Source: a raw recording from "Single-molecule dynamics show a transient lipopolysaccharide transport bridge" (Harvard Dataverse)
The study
The authors film single dye-labelled subunits of the machine (LptA, B, C, D or E), which carries LPS from the inner to the outer membrane, in bacteria inferred to be live Escherichia coli. Fast recordings are for tracking, slower ones for spot lifetimes. Some cells make altered LptC proteins or have LpxC inhibited, with controls.

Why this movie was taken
It is one of several recordings of labelled LptB, the cytoplasmic ATPase of the inner-membrane complex, in cells with an arabinose-inducible LptC-LptA fusion. This one is induced (concentration unknown); others are uninduced controls. LptB is inferred from the strain number. Grey spots are labelled LptB; tag and dye are unknown. TIRF lights only the cell side next to the coverslip; cell outlines are not shown. 150 frames, 0.10 s apart, 0 to 15.2 s, from the start of a 41 s recording; no stimulus during it. Spot-rich 30.7 µm crop, 0.080 µm per pixel, smoothed, background subtracted, fixed contrast, no bleach or drift correction. Spots may vanish by bleaching, blinking or leaving the lit zone; some may be dye on the glass. Brightness and spot counts are not comparable between movies.

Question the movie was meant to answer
How do single LptB molecules move when the LptC-LptA fusion is induced, compared with uninduced cells?

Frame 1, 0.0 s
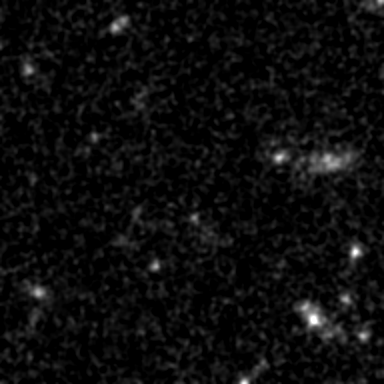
The system is the machine that carries newly made LPS to the outer membrane of, by inference, *E. coli*. In other work, two LptB subunits sit on the cytoplasmic face of LptF and LptG and hydrolyse ATP to power LPS extraction from the inner membrane. LPS then passes through LptC and a periplasmic bridge of LptA to LptD and LptE, which insert it into the cell surface. LptB's mobility should therefore report its partners: a bridged complex should be nearly held in place, an unbridged one should wander in the inner membrane, and unassembled LptB should move through the cytoplasm fast enough to blur. The induced LptC-LptA fusion could shift that balance by favouring bridges or by disturbing them; this recording needs the uninduced controls to tell.

At the start, labelled LptB appears as roughly a dozen compact spots, scattered as expected for sparse labelling. Two elongated hazes, each about 5 µm long, are probably rod-shaped cells holding several molecules; one contains an especially bright focus, perhaps overlapping molecules. The haze could come from mobile LptB, out-of-focus label or autofluorescence. Compact spots may be slow LptB or dye on the glass, and a single frame cannot show which ones move.

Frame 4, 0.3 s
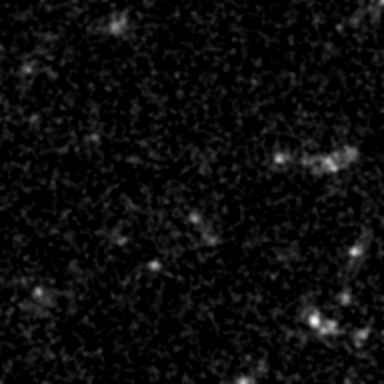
LptB already separates into a held fraction and a mobile fraction. Most compact spots, including the bright focus in the lower haze, stay in place to within about one or two camera pixels for 0.3 s. That fits LptB anchored in a bridged complex, but also a slowly diffusing membrane complex or dye on the glass, because 0.3 s is too short to tell them apart.

Around that held focus, the diffuse signal redistributes: it lies mainly on one side at first, then appears on the other side, 2 to 3 µm away along the presumed cell axis. A faint streak also develops beside a nearby steady spot, and the other hazy cell changes its texture. Membrane complexes usually cover only a few tenths of a micrometre in this time, so the shifting haze is probably LptB not docked on LptFG, moving through the cytoplasm. Several molecules blinking could mimic this. Autofluorescence, suggested earlier, explains these shifts poorly.

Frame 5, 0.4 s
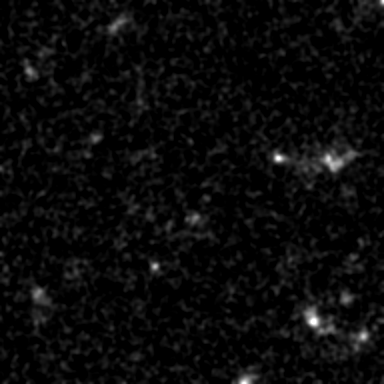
One LptB that had been held now stops being detected where it sat. The spot with the faint streak beside it, above the lower hazy cell, drops to near background within one 0.1 s frame, leaving only weak patches nearby. Single-step loss fits one dye bleaching or blinking. A more interesting possibility is that LptB left LptFG and entered the cytoplasm, where fast motion would spread its light. The streak makes that conceivable, but it could equally be a second molecule, and one disappearance cannot decide. A dimmer spot near the middle of the field is also lost.

Most other bright LptB spots, including the intense focus in the lower cell, stay put to within about a pixel or two, so the held fraction persists. In the upper hazy cell, signal spread along the cell at 0.3 s becomes concentrated toward one part. That again fits mobile LptB being redistributed, although blinking remains possible.

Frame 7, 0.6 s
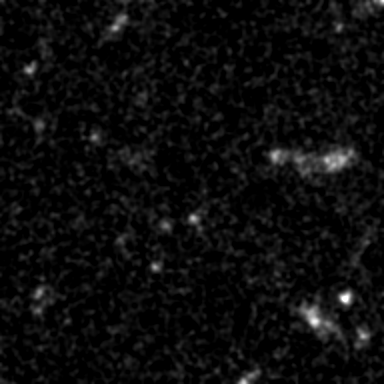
LptB stays divided between held and mobile molecules, and one held site suddenly brightens. The spot just above the lower hazy cell is dim at 0.4 and 0.5 s, then becomes one of the brightest at 0.6 s without moving by more than about a pixel. Capture of a second labelled LptB is possible, since each complex is known to hold two, but a blinking dye recovering or a passing molecule pausing there would look the same. Only persistence would favour capture.

In the upper hazy cell, the compact spot at one end loses its sharp peak by 0.5 s, and by 0.6 s the signal spreads along about 7 µm, perhaps one long cell or two end to end. That fits LptB moving within each exposure, although bleaching of the sharp spot within existing haze could contribute. The lower cell's focus stays put, and several isolated spots elsewhere persist, so the slow fraction, or dye on the glass, remains.

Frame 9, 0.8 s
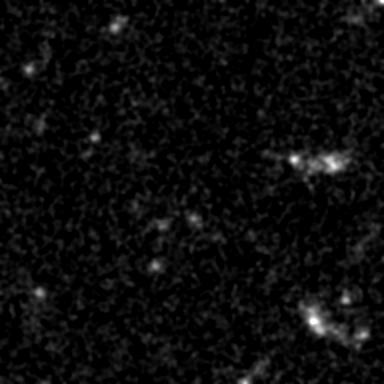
LptB's brightening above the lower hazy cell does not last: the site fades through 0.7 s and is dim again at 0.8 s, still in place. This weakens stable capture of a second subunit and favours blinking or a brief visit; a captured subunit that bleached quickly is still possible.

In the upper hazy cell, LptB at one end is compact at 0.7 s and gone by 0.8 s, while a spot about 1.6 µm along the cell becomes bright and sharp. A single molecule making that jump would be too fast for a membrane complex, and the second site was already faintly lit at 0.7 s. Two molecules are therefore more likely, one bleaching, blinking or leaving as the other slows or recovers.

The lower cell's intense focus stays held while its haze shifts, now reaching almost to the neighbouring spot. That suggests mobile LptB shares the cell with the held focus, and that the neighbouring spot may lie in that cell too.

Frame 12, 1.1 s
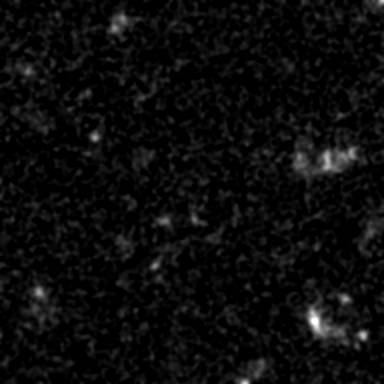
LptB in the upper hazy cell stops only briefly at one site but stays put at another. The site that looked sharp at 0.8 s dims by 0.9 s, partly recovers at 1.0 s and is a broad patch by 1.1 s, so retention there lasts about 0.1 s, unless blinking among several molecules mimics it. Some 2.7 µm farther along the same cell, a peak inside the brighter cluster has kept its place to about 0.1 µm in nearly every frame since the start, although surrounding haze often blurs it. Retention for a second is what docking on an anchored LptFG complex would give, so this cell holds both kinds of LptB. A dim gap now separates the two patches; it may lie between two end-to-end cells, but one uneven distribution cannot establish that.

In the lower cell, the haze draws back from the neighbouring LptB spot, leaving that spot compact and in place. Its intense focus has now stayed within a pixel or two for about a second, long enough that a freely diffusing membrane complex would probably have drifted farther. Bridge anchoring is therefore more plausible, but dye on the glass remains possible.

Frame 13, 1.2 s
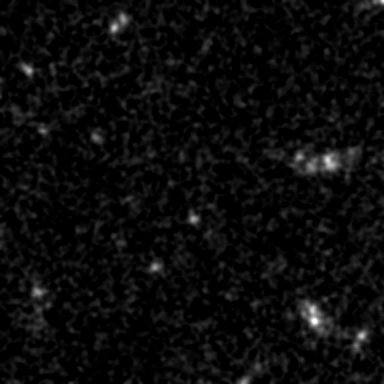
Mobile LptB in the lower cell redistributes again while the held focus does not move. The haze that trailed about 2.5 µm to one side at 1.1 s is mostly gone, and signal now gathers on the focus's other side, with a second peak roughly 1 µm away. This repeats the side-switching seen at 0.3 s, as expected for undocked LptB exploring the cytoplasm around an anchored molecule, though several blinking dyes could still produce it.

The site just above this cell, compact at 1.1 s, falls to background in one step. Until now it had kept a steady level, roughly doubled for a moment at 0.6 s, and never actually went dark. One dye bleaching, on held LptB or on the glass, therefore explains the loss better than a single blinking dye or repeated captures and releases; the brief doubling fits a second label passing through.

In the upper hazy cell, LptB signal now fills much of the dim gap noted at 1.1 s, so that gap is poor evidence for a boundary between two cells. It more likely reflected where the mobile molecules happened to be.

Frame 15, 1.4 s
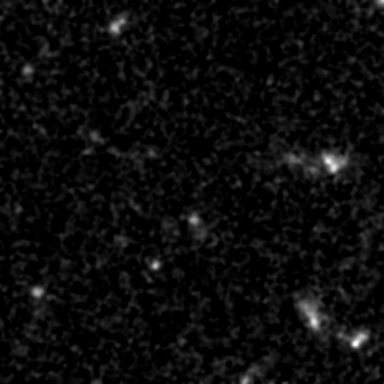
The lower cell's LptB focus dips only modestly between 1.3 and 1.4 s, by about a quarter, and does not move, while broad haze persists beside it. A change of that size needs no loss of a subunit: mobile LptB leaving the spot's surroundings, or ordinary dye fluctuation, would do. The held molecule is still there.

The neighbouring LptB signal is less simple than a single held spot, as I described it earlier. Its strongest point shifts by about 0.9 µm, but to a flank already lit at 1.2 s, so two molecules fluctuating or one slowly moving molecule could explain it.

In the upper hazy cell, weak peaks come and go at 1.3 s, but the bright site of 1.2 s remains lit among them and dominates again at 1.4 s. This fits one retained LptB in a changing pool better than repeated arrivals at that site. Several isolated spots remain fixed, sustaining the held fraction or glass-bound label.

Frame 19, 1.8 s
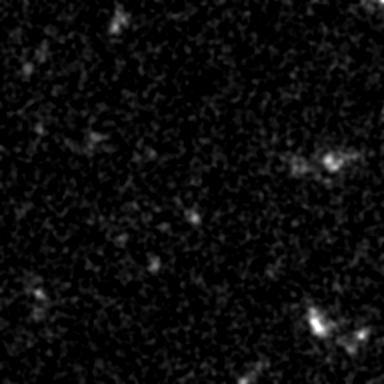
A second LptB now lies beside the lower cell's held one. The focus becomes intense at 1.6 s, when a second peak can be made out about 0.6 µm from it, and the joint signal is elongated at 1.7 and 1.8 s as the two peaks reach about 0.7 µm apart. The held peak itself stays within about a pixel or two of its old position. A held molecule overlapped by a slow neighbour explains the brightening and elongation without a blinking dye; whether the neighbour is moving or only overlapping is not yet clear.

The neighbouring signal near this cell now shows two peaks about 1 µm apart, visible together while their relative brightness reverses. This favours two LptB molecules over the single slow mover I offered earlier.

In the upper hazy cell, the bright site stays lit throughout while signal fills and then leaves the gap beside it. It has kept the same place since the movie began, 1.8 s ago, so LptB there is retained far longer than the 0.1 s pauses elsewhere in this cell, although its broad shape could hide several confined or exchanging molecules. Isolated spots elsewhere remain held.

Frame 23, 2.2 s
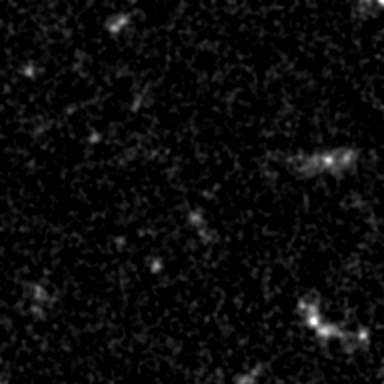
LptB slides away from the held molecule in the lower cell. The neighbour that lay about 0.7 µm from the focus at 1.8 s is about 1.0 µm away at 2.0 to 2.1 s and 1.2 µm away at 2.2 s, passing through the positions between, while the focus stays within about 0.1 µm. Two fixed molecules changing in relative brightness would not give those intermediate positions. Half a micrometre in 0.4 s is the pace of a protein diffusing in the inner membrane, roughly 0.05 to 0.4 µm² per second in other *E. coli* work, whereas free cytoplasmic protein moves at 5 to 10 (PMC4276291). An LptB-LptFG complex without a bridge is therefore the likeliest mover, though one short path is thin evidence.

By 2.2 s, signal reaches toward the neighbouring pair, again suggesting a shared cell.

In the upper cell, LptB spreads along the axis and briefly brightens at a far site at 2.0 s, while a peak stays at the long-occupied bright site and is sharp at 2.2 s. That supports longer retention among mobile molecules, though exchange at that site remains possible.

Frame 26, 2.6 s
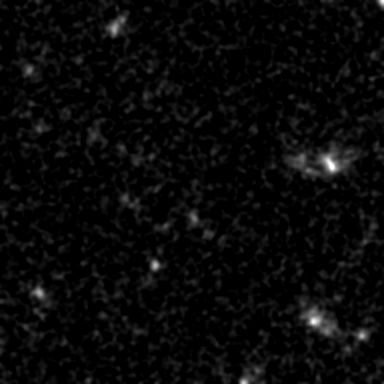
LptB that was sliding away from the lower cell's focus slows about 1.4 µm from it and then fades. It is sharp at 2.3 and 2.4 s, almost as bright as the focus, and gives way to haze by 2.6 s, while the focus stays within about a pixel. A membrane complex pausing, or meeting a partner, would look like this, but the pause is too short to call anchoring. Its fading fits bleaching, blinking or release from its complex; the haze left behind is not proof of release.

In the upper cell, the sharp LptB peak of 2.2 s sinks into broad signal at 2.3 and 2.4 s, then returns at the same place by 2.6 s. Its elongation at 2.6 s arises because a second peak, about 0.8 µm away, is lit beside it. A retained LptB that dims for two frames explains the return more simply than departure and recapture, and two retained molecules may sit close together here. A blinking dye would match as well.

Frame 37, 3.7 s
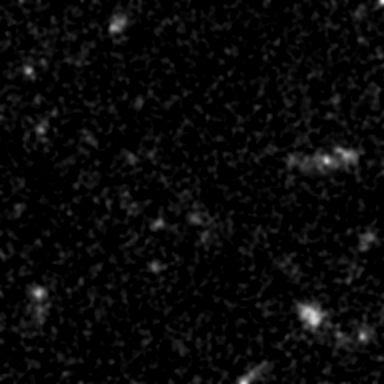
The lower cell keeps its LptB held through this interval. The focus stays within about a pixel through 3.5 s while surrounding haze changes. At 3.7 s it is dim and outshone by a broad patch centred about 0.4 µm away, but a weaker peak can still be found at its old place. Mobile LptB gathering beside a held molecule, or a partial dye dip, explains this; neither release nor a sudden slide is needed.

In the upper cell, haze spreads widely by 3.0 s, yet the LptB peak near the 2.6 s site keeps reappearing at the same place, clearly at 3.1 s and more weakly at 3.7 s. One LptB retained there for over three seconds fits better than repeated brief returns. Its companion, about 0.8 µm away, fades after about 3.4 s.

Mobile LptB may occupy more cells than I described. Diffuse signal up to about 2 µm long comes and goes beside the spot at the bottom edge and beside the lower-left spot. Both spots therefore probably lie in cells, making stray dye on the glass less likely there.

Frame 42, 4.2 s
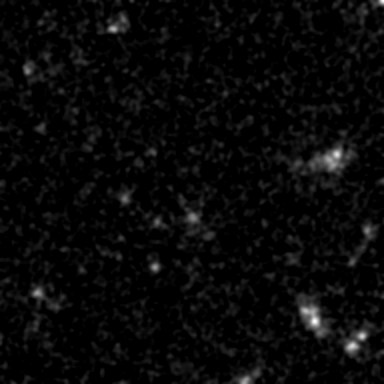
The lower cell's LptB focus regains its contrast, so its broadening at 3.7 s was not a lasting release. By 3.9 s it is again bright and compact at its old position, and it stays there to 4.2 s, now beside a second peak about 1 µm away. A molecule held throughout, with other LptB passing over it, fits this.

The neighbouring pair also returns: one LptB never moves, while its partner, 1.2 to 1.4 µm away, reappears at 4.1 s and outshines it by 4.2 s. Blinking recovery is simplest; arrival of a mobile molecule remains possible.

Near the right edge, LptB stays compact from 3.8 to 4.1 s, with a small excursion at 4.0 s, then dims as a thin trail reaches nearly 3 µm from it. Undocked LptB running along a cell could leave such a trail, but fainter signal already lay there at 4.0 s, so release is unproven.

In the upper cell, mobile LptB spreads, then gathers toward one end and outshines the LptB still retained at the long-held site.

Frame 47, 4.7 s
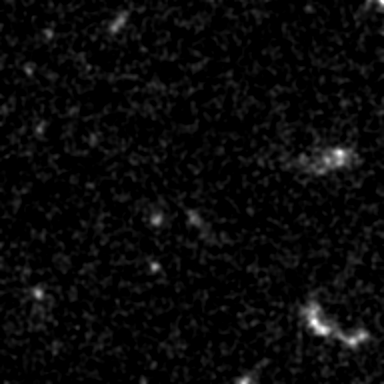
LptB in the lower cell keeps its held focus, staying within about a pixel most of the time, but its companion changes place. The second peak, on the far side at 4.2 s, appears about 1 µm away on the side facing the neighbouring pair from 4.3 s. Since one molecule fades as another site lights, blinking or brief retention of mobile LptB fits better than one molecule crossing the focus.

In the neighbouring pair, one LptB stays put while its partner's peak shifts gradually by about 0.4 µm. That pace suits slow drift of a membrane complex, though overlapping mobile LptB could pull the peak. By 4.7 s dim signal joins the pair to the lower cell, but it bends sharply, so two cells touching near their poles now seem as likely as the shared cell I proposed.

The upper cell's LptB spreads along the axis by 4.4 s and is concentrated toward the same end by 4.6 to 4.7 s, while its long-held peak persists, dimmer, beside that cluster. Near the right edge, all clear LptB signal is lost by 4.6 s, through bleaching, blinking or departure.

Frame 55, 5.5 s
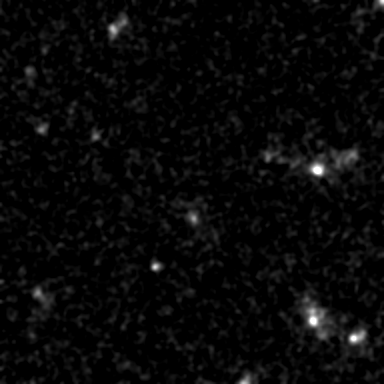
LptB in the upper cell loses a molecule that had been held since the movie began. The long-occupied site keeps its peak to about 5.0 s, then drops within a frame or two to the level of the haze, so LptB stayed there at least 5 s before its dye bleached or it left. Signal then extends along most of the axis, and a compact LptB appears about 1.1 µm from the lost site at 5.2 s, blurs at 5.4 s and is intense at 5.5 s. It could be the released molecule pausing, but nothing traces it there, and blinking is possible.

In the neighbouring pair, the drifting partner stops. It moves about 0.3 µm more until roughly 5.0 s, having covered about 1 µm since it appeared, then stays within 0.1 µm, about 0.75 µm from its fixed neighbour. Slow drift ending in a halt is what capture of a membrane complex into an anchored bridge would give.

The lower cell's focus stays held. Near the middle, one LptB weakens, shifts by roughly half a micrometre and is lost by 5.4 s. Its neighbour stays fixed, so stage drift is unlikely.

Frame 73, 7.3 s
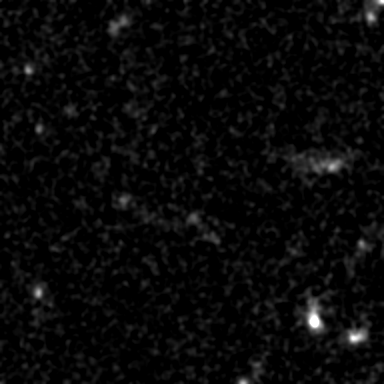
LptB's sharp stop in the upper cell is short-lived, arguing against lasting docking. By 5.6 s the peak is gone and signal spreads along much of the axis. LptB then brightens briefly at one end at 6.1 to 6.4 s, and by 7.0 to 7.3 s gathers toward the other side. This fits mostly mobile LptB with brief pauses, although blinking dyes could mimic the pauses.

In the neighbouring pair, the partner that drifted and stopped has now stayed within about 0.1 µm for more than 2 s, strengthening the case for capture. In the lower cell, a second LptB about 1.4 µm from the focus at 6.5 s closes to about 0.5 µm by 7.1 to 7.2 s, again at the pace of a membrane complex, while the focus stays held.

A steady, compact LptB near the middle vanishes in one step at 5.8 s and stays dark, as a single bleaching dye would. Near the right edge, LptB returns as a streak about 3 µm long at 6.4 s, then as a compact spot at 7.3 s roughly 1 µm from the streak's brighter end. In the upper corner, haze at 7.0 s gives way to a compact spot, suggesting slowing or capture.

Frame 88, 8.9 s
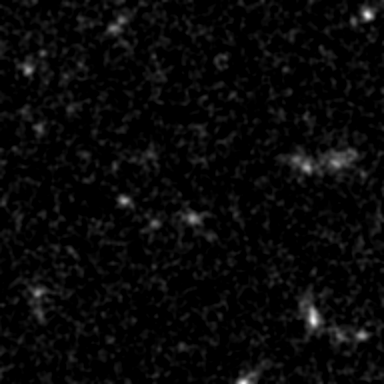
The upper-corner LptB now looks held, not merely slowed. The compact spot that replaced the haze remains for 1.6 s, apart from dimming at about 7.9 to 8.0 s, and moves only about 0.4 µm, supporting the capture suggested at 7.3 s, although a recovered dye could look similar.

The LptB near the right edge does the opposite: compact through 7.5 s, it becomes a broad patch about 1 µm away by 7.9 s and is nearly lost by 8.2 s. Release into mobile motion would explain this, as would one molecule bleaching while another passes.

The neighbouring pair loses the partner that had drifted in and stopped. Its signal drops in a single step near 7.7 s, after about 2.6 s fixed in place, while its neighbour stays. A step fits bleaching or sudden departure, so 2.6 s is only a minimum for how long LptB was bound. The lower cell's focus also stays held within shifting haze.

Near the middle, two LptB spots about 6 µm apart hold their positions while faint signal appears and changes between them, suggesting mobile LptB in otherwise unseen cells.

Upper-cell LptB gathers at 7.9 s where a dim gap lies at 8.9 s, so this gap too reflects redistribution or blinking better than a boundary.

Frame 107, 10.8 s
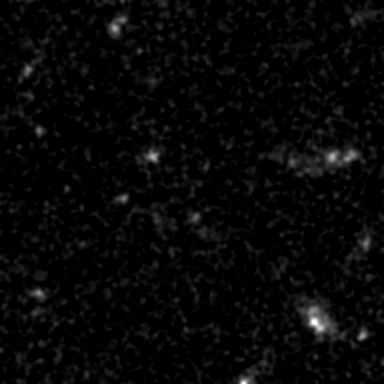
Near the right edge, LptB goes from mobile to held. A faint streak at 9.2 s gives way to a compact spot by 9.5 s, which stays within about 0.2 µm through 10.8 s although its brightness rises and falls. Undocked LptB being captured by an anchored complex would produce this sequence, but a fixed dye recovering as another molecule passes could too.

The upper-corner LptB has the opposite fate: held since 7.3 s, it is lost between 9.8 and 10.2 s. Faint haze there at 10.8 s allows release, but bleaching is simpler.

Between the two middle LptB spots, a third is retained near one place until 10.5 s and is only a dim patch by 10.8 s, so retention there can last over a second. Another LptB sharpens nearby at 10.8 s, too recently to call docking.

In the lower cell, the focus shifts by no more than 0.4 µm while the haze rearranges around it. Upper-cell LptB fills the old gap by 9.5 s and keeps redistributing, ending with two peaks at one end, again suggesting a mostly mobile pool.

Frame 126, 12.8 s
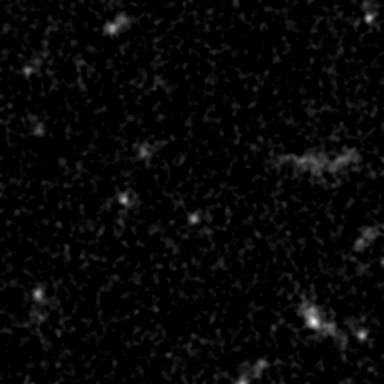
Near the right edge, LptB is released or lost and then retained again. It slides about 0.6 µm around 10.9 to 11.0 s, spreads at 11.1 s and fades, then a compact LptB is back from about 11.5 s and stays within 0.2 µm until about 12.4 s before shifting and broadening by 12.8 s. Retention for about a second at a time is longer than the 0.1 s pauses seen in the upper cell, and fits temporary capture or a membrane complex slowing, though it could be two different molecules.

The middle LptB that had only just sharpened at 10.8 s does not behave as anchored: it fades by 11.1 s, reappears about 0.4 µm away by 11.4 s, and is weak by 12.8 s. The two long-lived middle spots, by contrast, keep their places. The upper-corner LptB returns by 11.8 s and stays put for a second, so its earlier loss was blinking, or another molecule has been retained there; permanent bleaching of a single dye no longer suffices.

The lower cell's focus brightens by about a third, in place, from about 11.4 to 12.3 s, then dims as haze extends alongside. A second LptB could have joined temporarily, but blinking suffices.

Upper-cell LptB loses its two peaks by 11.1 s and stays spread along the axis, as a mostly mobile pool would.

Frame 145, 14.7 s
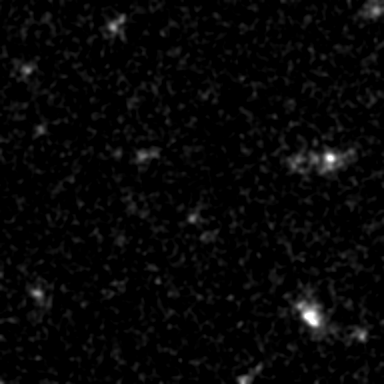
LptB in the upper cell passes from mobile to retained, and its path can be followed. A peak near one end at 13.0 s travels about 0.7 µm along the cell, is intense and compact by 13.7 s, wavers by about 0.4 µm until 14.1 s, and is then fixed to within about 0.1 µm through 14.7 s. It stops within about 0.3 µm of the place where LptB was held for the first 5 s. Docking on LptFG that is anchored there would produce this sequence, although a chance return or a dye recovering over moving haze remains possible.

The held fraction is also losing members. One of the two long-lived middle LptB spots is lost between about 13.6 and 13.9 s, probably by bleaching; the other stays put. The upper-corner LptB remains compact through 14.4 s, then is about 0.5 µm farther on and broader at 14.7 s, as a released membrane complex might be.

Near the right edge, LptB disappears and returns as a diffuse patch about 2 µm away at 14.1 s, further supporting a mobile pool there.

The lower cell's focus stays within about 0.3 µm while brightening by roughly a third from 13.4 to 13.9 s. Whether induction changes the held-to-mobile balance still needs the uninduced controls.

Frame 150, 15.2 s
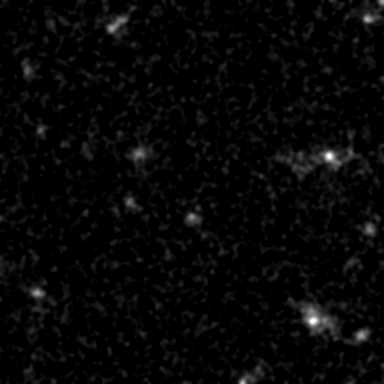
LptB in the upper cell stays retained: the peak that became compact at 13.7 s is still compact at 15.2 s and has moved less than 0.2 µm over the last second, while haze keeps changing along the rest of the cell. A held molecule within a mobile pool is what docking on an anchored LptFG complex would give. At 1.5 s it outlasts the brief pauses seen earlier, although it is shorter than the 5 s stay at nearly the same place at the start. Because it travelled before stopping, a dye fixed on the glass fits poorly.

In the upper corner, the LptB that began shifting before 14.7 s carries on toward the field's edge through 14.9 s, so slow membrane drift remains a fair reading. A second peak about 1.5 µm from it is visible by 15.1 s and is the brighter one at 15.2 s, probably another molecule.

The lower cell's focus dims at 14.9 s and partly recovers in place, while haze twice reaches toward the neighbouring spot along the same bent path. Near the right edge, LptB reappears as a streak, then a fluctuating spot whose strongest point shifts by up to about 0.8 µm, still too unsettled to call captured.

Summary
LptB is the cytoplasmic ATPase that, in other work, docks on LptFG to power LPS extraction toward the LptC-LptA bridge. In these presumed *E. coli* cells LptB showed three behaviours. Held LptB stayed within about 0.1 µm: the lower cell's focus throughout (partly obscured at 3.7 s), and a peak in the upper cell from 0 to 5.0 s.

Slowly moving LptB could be followed as continuous paths. One slid about 0.8 µm from the lower cell's focus (1.6 to 2.4 s), another approached it (6.5 to 7.2 s), and one beside the lower cell drifted about 1 µm (4.1 to 5.0 s), stopped for 2.6 s and vanished in one step. A further molecule in the upper cell travelled about 0.7 µm and stopped from 13.7 s. This pace suits a membrane protein (PMC4276291).

Other signal redistributed over micrometres within tenths of a second, probably undocked cytoplasmic LptB, although unbound dye or blinking could contribute. Single-step losses could be bleaching, blinking or release.

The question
This movie answers the question partly. With the fusion induced, LptB is found held, drifting slowly and spread through cells, and single molecules pass from drifting to held (5.0 and 13.7 s). Stays of at least 5.0 and 2.6 s ended in abrupt loss, so they are minimum binding times. The isolated spots are weaker evidence: in three sister recordings with cell outlines, two of them uninduced, about half or more of the long-lived fixed spots lay off the cells, so some here are probably dye on the glass. The comparison is not answered. Uninduced recordings also contain fixed spots and cell-filling haze, so their coexistence does not show an effect of induction; fusion levels are unknown, and the crops were chosen for their spots. Displacements of molecules inside outlined cells, from matched full fields, are needed.

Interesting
1. Upper-cell LptB was held twice at nearly the same place (0 to 5.0 s and 13.7 to 15.2 s, within about 0.3 µm), the second time after travelling there. An anchored LptFG complex might recapture LptB. Confidence is low to moderate, because two events could coincide by chance. Recurrence could be tested against simulated diffusion, with LptF labelled in a second colour.

2. Beside the lower cell, LptB drifted, halted about 0.75 µm from a fixed neighbour and stayed 2.6 s (5.0 to 7.6 s). The halt is clear, but its cause is not: completing a bridge is one possibility, a membrane obstacle another. Two-colour tracking of LptB with LptA or LptD would test this.

3. Two presumed cells carry abundant shifting haze, while several held spots have little around them. Cells may differ in undocked LptB, perhaps because arabinose switches cells on at different times (PMC3935871). Confidence is low, because labelling and TIRF depth vary and some bare spots may be on the glass. Cell outlines, a fusion-level reporter and a free-dye control would test this.

